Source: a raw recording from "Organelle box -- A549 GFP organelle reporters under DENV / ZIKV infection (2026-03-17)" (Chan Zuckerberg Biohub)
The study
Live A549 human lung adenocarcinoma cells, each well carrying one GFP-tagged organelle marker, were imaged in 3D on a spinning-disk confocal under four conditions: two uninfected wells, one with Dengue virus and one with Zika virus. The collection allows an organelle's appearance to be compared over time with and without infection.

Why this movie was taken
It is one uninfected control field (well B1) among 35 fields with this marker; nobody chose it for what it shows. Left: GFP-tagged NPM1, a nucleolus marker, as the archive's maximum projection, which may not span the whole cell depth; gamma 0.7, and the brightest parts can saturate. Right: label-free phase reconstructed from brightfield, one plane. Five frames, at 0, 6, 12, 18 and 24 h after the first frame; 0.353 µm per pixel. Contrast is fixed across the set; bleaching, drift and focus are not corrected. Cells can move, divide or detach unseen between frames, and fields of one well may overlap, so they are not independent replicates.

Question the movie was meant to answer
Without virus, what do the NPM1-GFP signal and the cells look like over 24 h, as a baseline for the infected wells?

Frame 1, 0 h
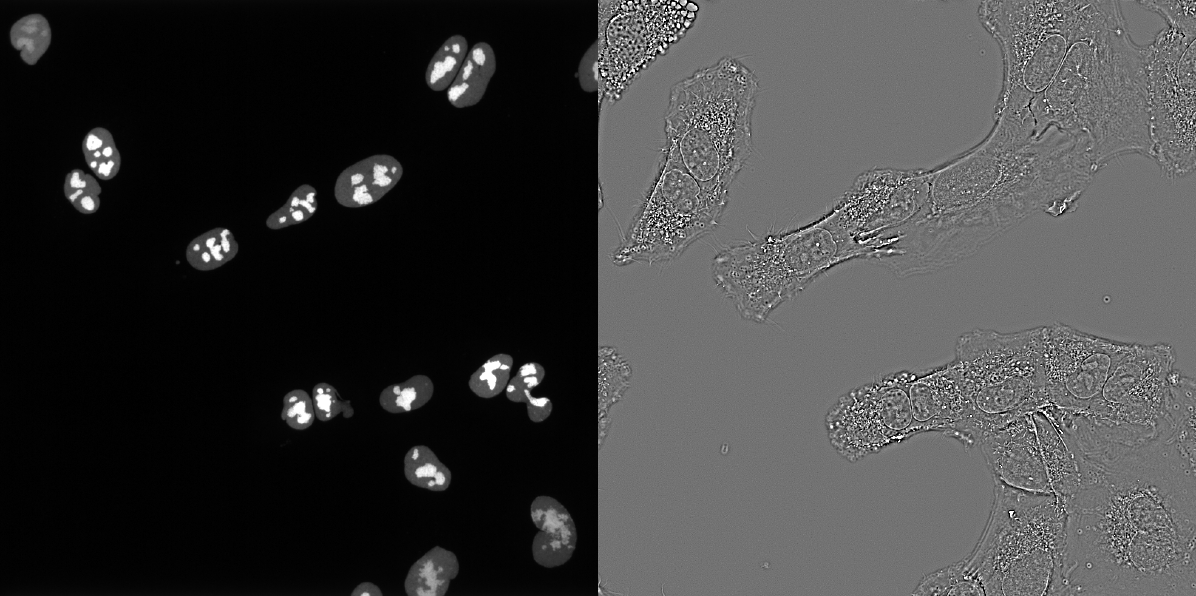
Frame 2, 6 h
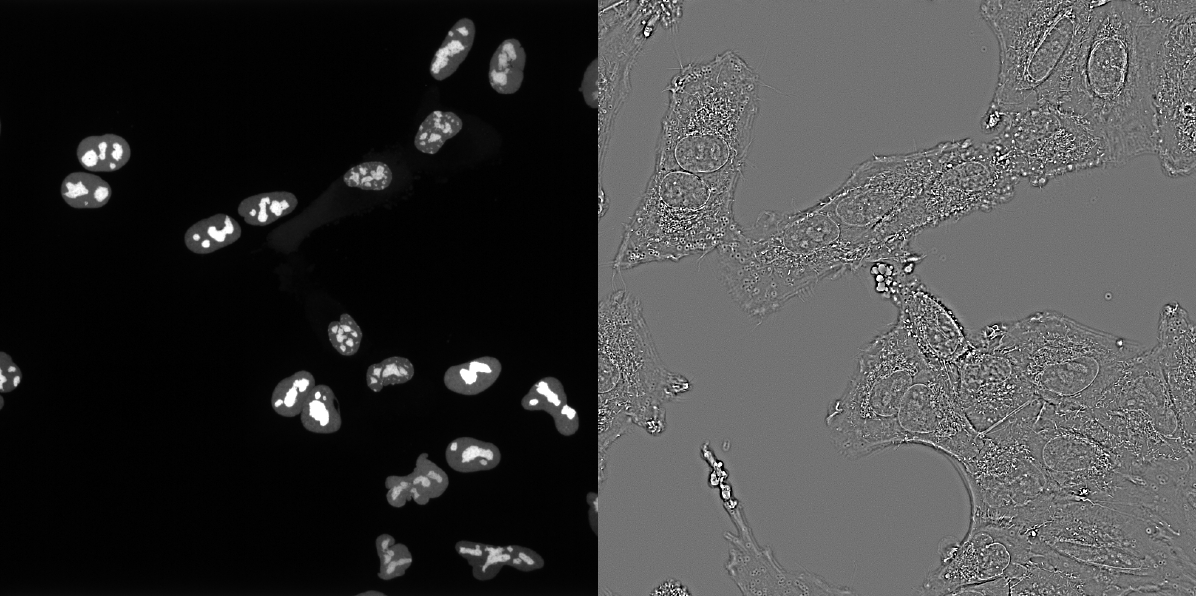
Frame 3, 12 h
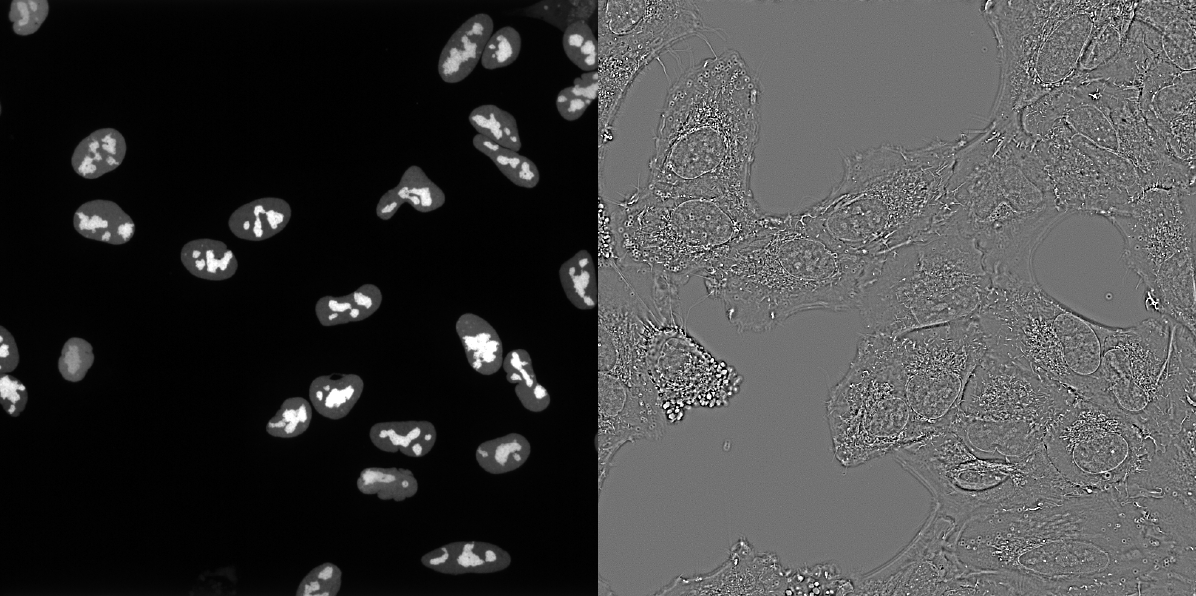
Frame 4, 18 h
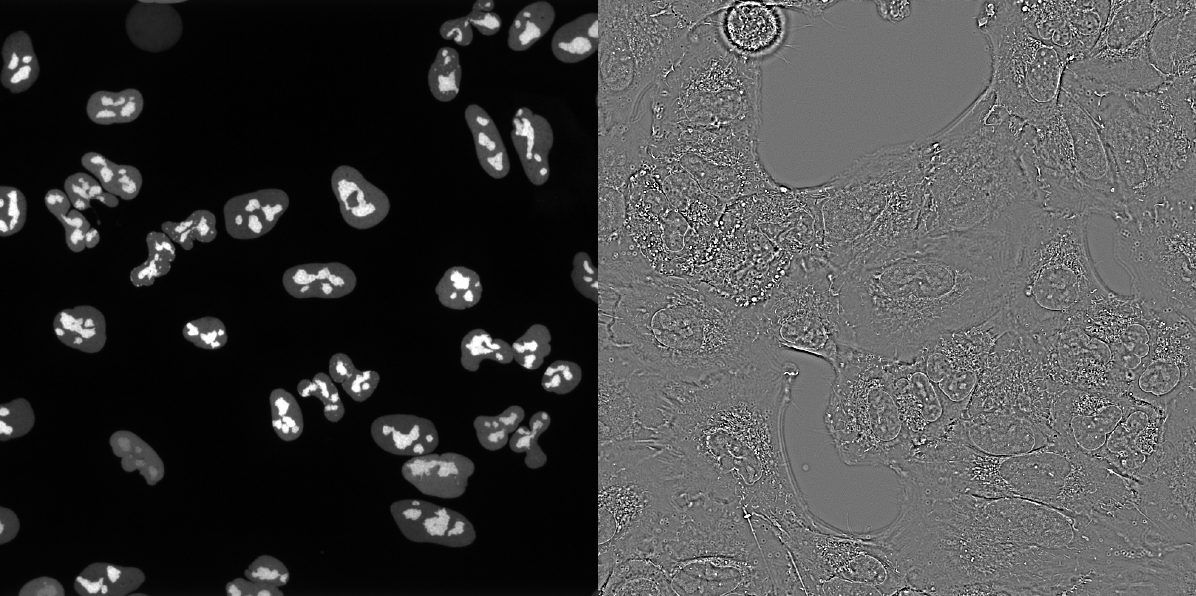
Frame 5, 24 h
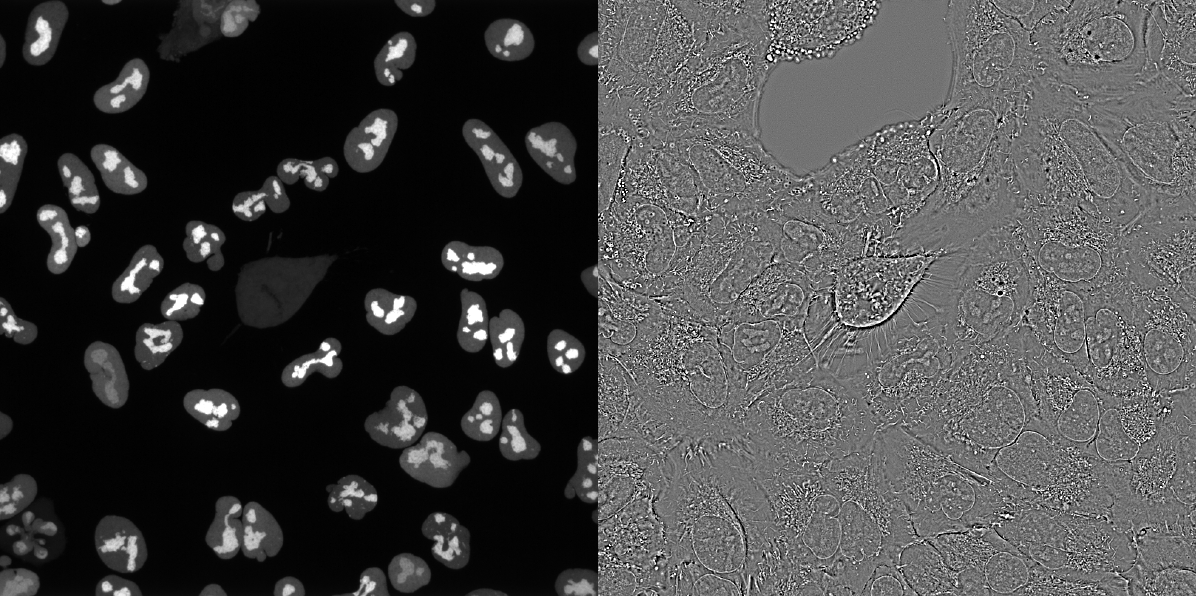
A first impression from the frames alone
Weak nucleolar NPM1 retention may be a stable state lasting at least 12 h rather than a prelude to death. Frames: in each of the last three frames, one nucleus in roughly this area has a strong nucleoplasmic NPM1 pool but a poorly contrasted nucleolus. Its neighbours keep bright, well-defined nucleoli. At 12 h the cell is packed with vesicles; at 18 h the matching nucleus lies in a well-spread cell. Established: NPM1 moves to the nucleoplasm in several kinds of nucleolar stress. Inference: if this is one cell, it stayed in a low-retention state for 12 h, lost its compact vesicle-packed form and survived. That would suggest low rRNA output, quiescence or adaptation rather than terminal damage, and such cells could pass for infected ones. Continuity across six-hour gaps is not proven.

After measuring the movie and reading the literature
Weak-nucleolus cells that may persist for a day
A minority of nuclei in this cell line hold much less of the tagged protein NPM1 in their nucleoli, and a few that could be followed by eye seem to stay that way for up to a day, possibly through one division, with or without virus; why is untested.

What could not be tested comes first: there is no fine time-lapse, z-slice, total-NPM1 stain, rRNA label or genotype, so continuity rests on the eye across 6 h gaps and the cause is untested.

The observation itself is real. In 3 of 3 frames the named nucleus has a nucleolus-to-nucleoplasm ratio of 1.6-1.9, where typical nuclei have about 4.8. The nucleolus is dim; the nucleoplasm is raised above neighbours only at 12 h. One cell could account for it: total signal is steady from 12 to 18 h, and the 18 and 24 h nuclei share an indentation and groove. But the moves would be 40 and 31 µm, and other weak nuclei are in the field, so I leave about 40% for different cells.

Other movies bear on the larger question. Weak nuclei occur in 5 of 5 opened, uninfected or not. Ratios across six fields form two groups, near 1.8 and 4.6, although the low group includes some freshly divided cells, so its 11% overstates the persistent kind. Two series stay weak for five frames fairly clearly, in uninfected1_6 and ZIKV_3; a third, in uninfected2_2, loses brightness and is less certain. One likely division, in ZIKV_3, is followed by two weak nuclei, but the second was not measured as weak at 6 h. In uninfected1_2 two weak nuclei become about four, possibly by entry from outside. Only 18 of 45 weak nuclei have a weak nearest nucleus in the next frame: above the shuffled 13%, but 27 do not.

So persistence in living cells is supported in a few cases, and inheritance is a possibility. Low rRNA output, quiescence and adaptation are untested; the one likely division weakens quiescence for that cell alone. Clonal reporter variation is my leading inference. Tagged clones with diverse alleles are documented in iPSCs (PMC11037917), but the record does not say how this line was made. Against a purely reporter cause, weak cells have smaller nuclei, more granular surroundings, higher nucleoplasm and somewhat lower nucleolar phase contrast.

Maximum projection could contribute if tall cells' nucleoli lie outside the stack; the flat, sharp 18 and 24 h nuclei make that unlikely, not impossible. Saturation would act in the opposite direction.

No paper accompanies the data and ten searches found no report of such cells. The nearest paper opened concerns acute stress release (PMC5133708). What remains new is a long-lasting weak-nucleolus minority in untreated cells, which could be mistaken for an infection phenotype.

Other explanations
1. A real long-lived physiological state (low rRNA output, altered NPM1 modification or partners): about 25%. For: the nuclear size, texture and phase differences above. Strict quiescence is weakened only by the 1 likely division.
2. Acute nucleolar stress or prelude to death: about 10%. For: stress sends NPM1 to nucleoplasm (PMC5133708). Against: the 2-3 followed series stay for up to 24 h and none was seen to die; short-lived cases among the unfollowed are not excluded.
3. Cell-cycle phase: explains part of the class (freshly divided cells are in it), but about 5% as explanation of the 24 h series. New daughters in uninfected1_2 appear bright one frame later (by eye).
4. Projection or focus: about 10%. The archive's projection may not span the depth, so taller cells could have nucleoli outside the stack. Against: the flat 18 and 24 h nuclei are sharp and weak, and neighbours in the frame are normal. Z-slices are needed. Saturation only lowers normal cells' ratios.
5. Three different cells in the main movie: about 40%.
6. Free GFP: below 5%.
7. Virus: not required; fields have 4-21% weak in four uninfected movies, 4% in DENV_4, 9% in ZIKV_3, repeated nucleus-frames with some early-G1 cells. But the likely division was in a Zika well, and no channel marks infected cells.

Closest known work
Nearest opened: PMC5133708 (selected passages): stress drives NPM1 to the nucleoplasm within minutes. Same: lower nucleolar NPM1. Left as new: weak nucleoli in untreated cells, apparently lasting up to 24 h.
- PMC11037917 (opened, selected passages): tagged iPSC clones carry diverse genotypes with mutated tags and indels, and vary in brightness. Same: the kind of heterogeneity proposed. Differs: iPSC; no NPM1 or altered nucleolar retention in the passages returned.
- PMC13663732 (opened, selected passages): tyrosine-phosphorylated NPM1 is mainly nucleoplasmic; UVC redistributes NPM1. No persistent subpopulation in the passages returned.
- PMC8304368 (not opened; abstract): NPM1 mutants losing one tryptophan partly leave the nucleolus, to cytoplasm, in leukaemia.
- PMC11347172 (not opened; opening of abstract): method for nucleolar-nucleoplasmic shuttling under DNA damage.

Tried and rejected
- Proving the main-movie cell's identity: not possible.
- Infection dependence: no consistent pattern; too few independent fields.
- Free GFP: cytoplasmic ring almost unchanged.
- Vesicle packing as a marker of the state or of damage: texture is higher in the class, but the main 18 h nucleus is at the 39th percentile, and very granular borders appear on apparently freshly divided cells in ZIKV_3.
- Purity of the weak class: the threshold of 2.2 also catches freshly divided cells; entries with nucleoplasm below 20 were excluded from class statistics, but dim ones above 20 remain. The class was not re-measured after removing them.

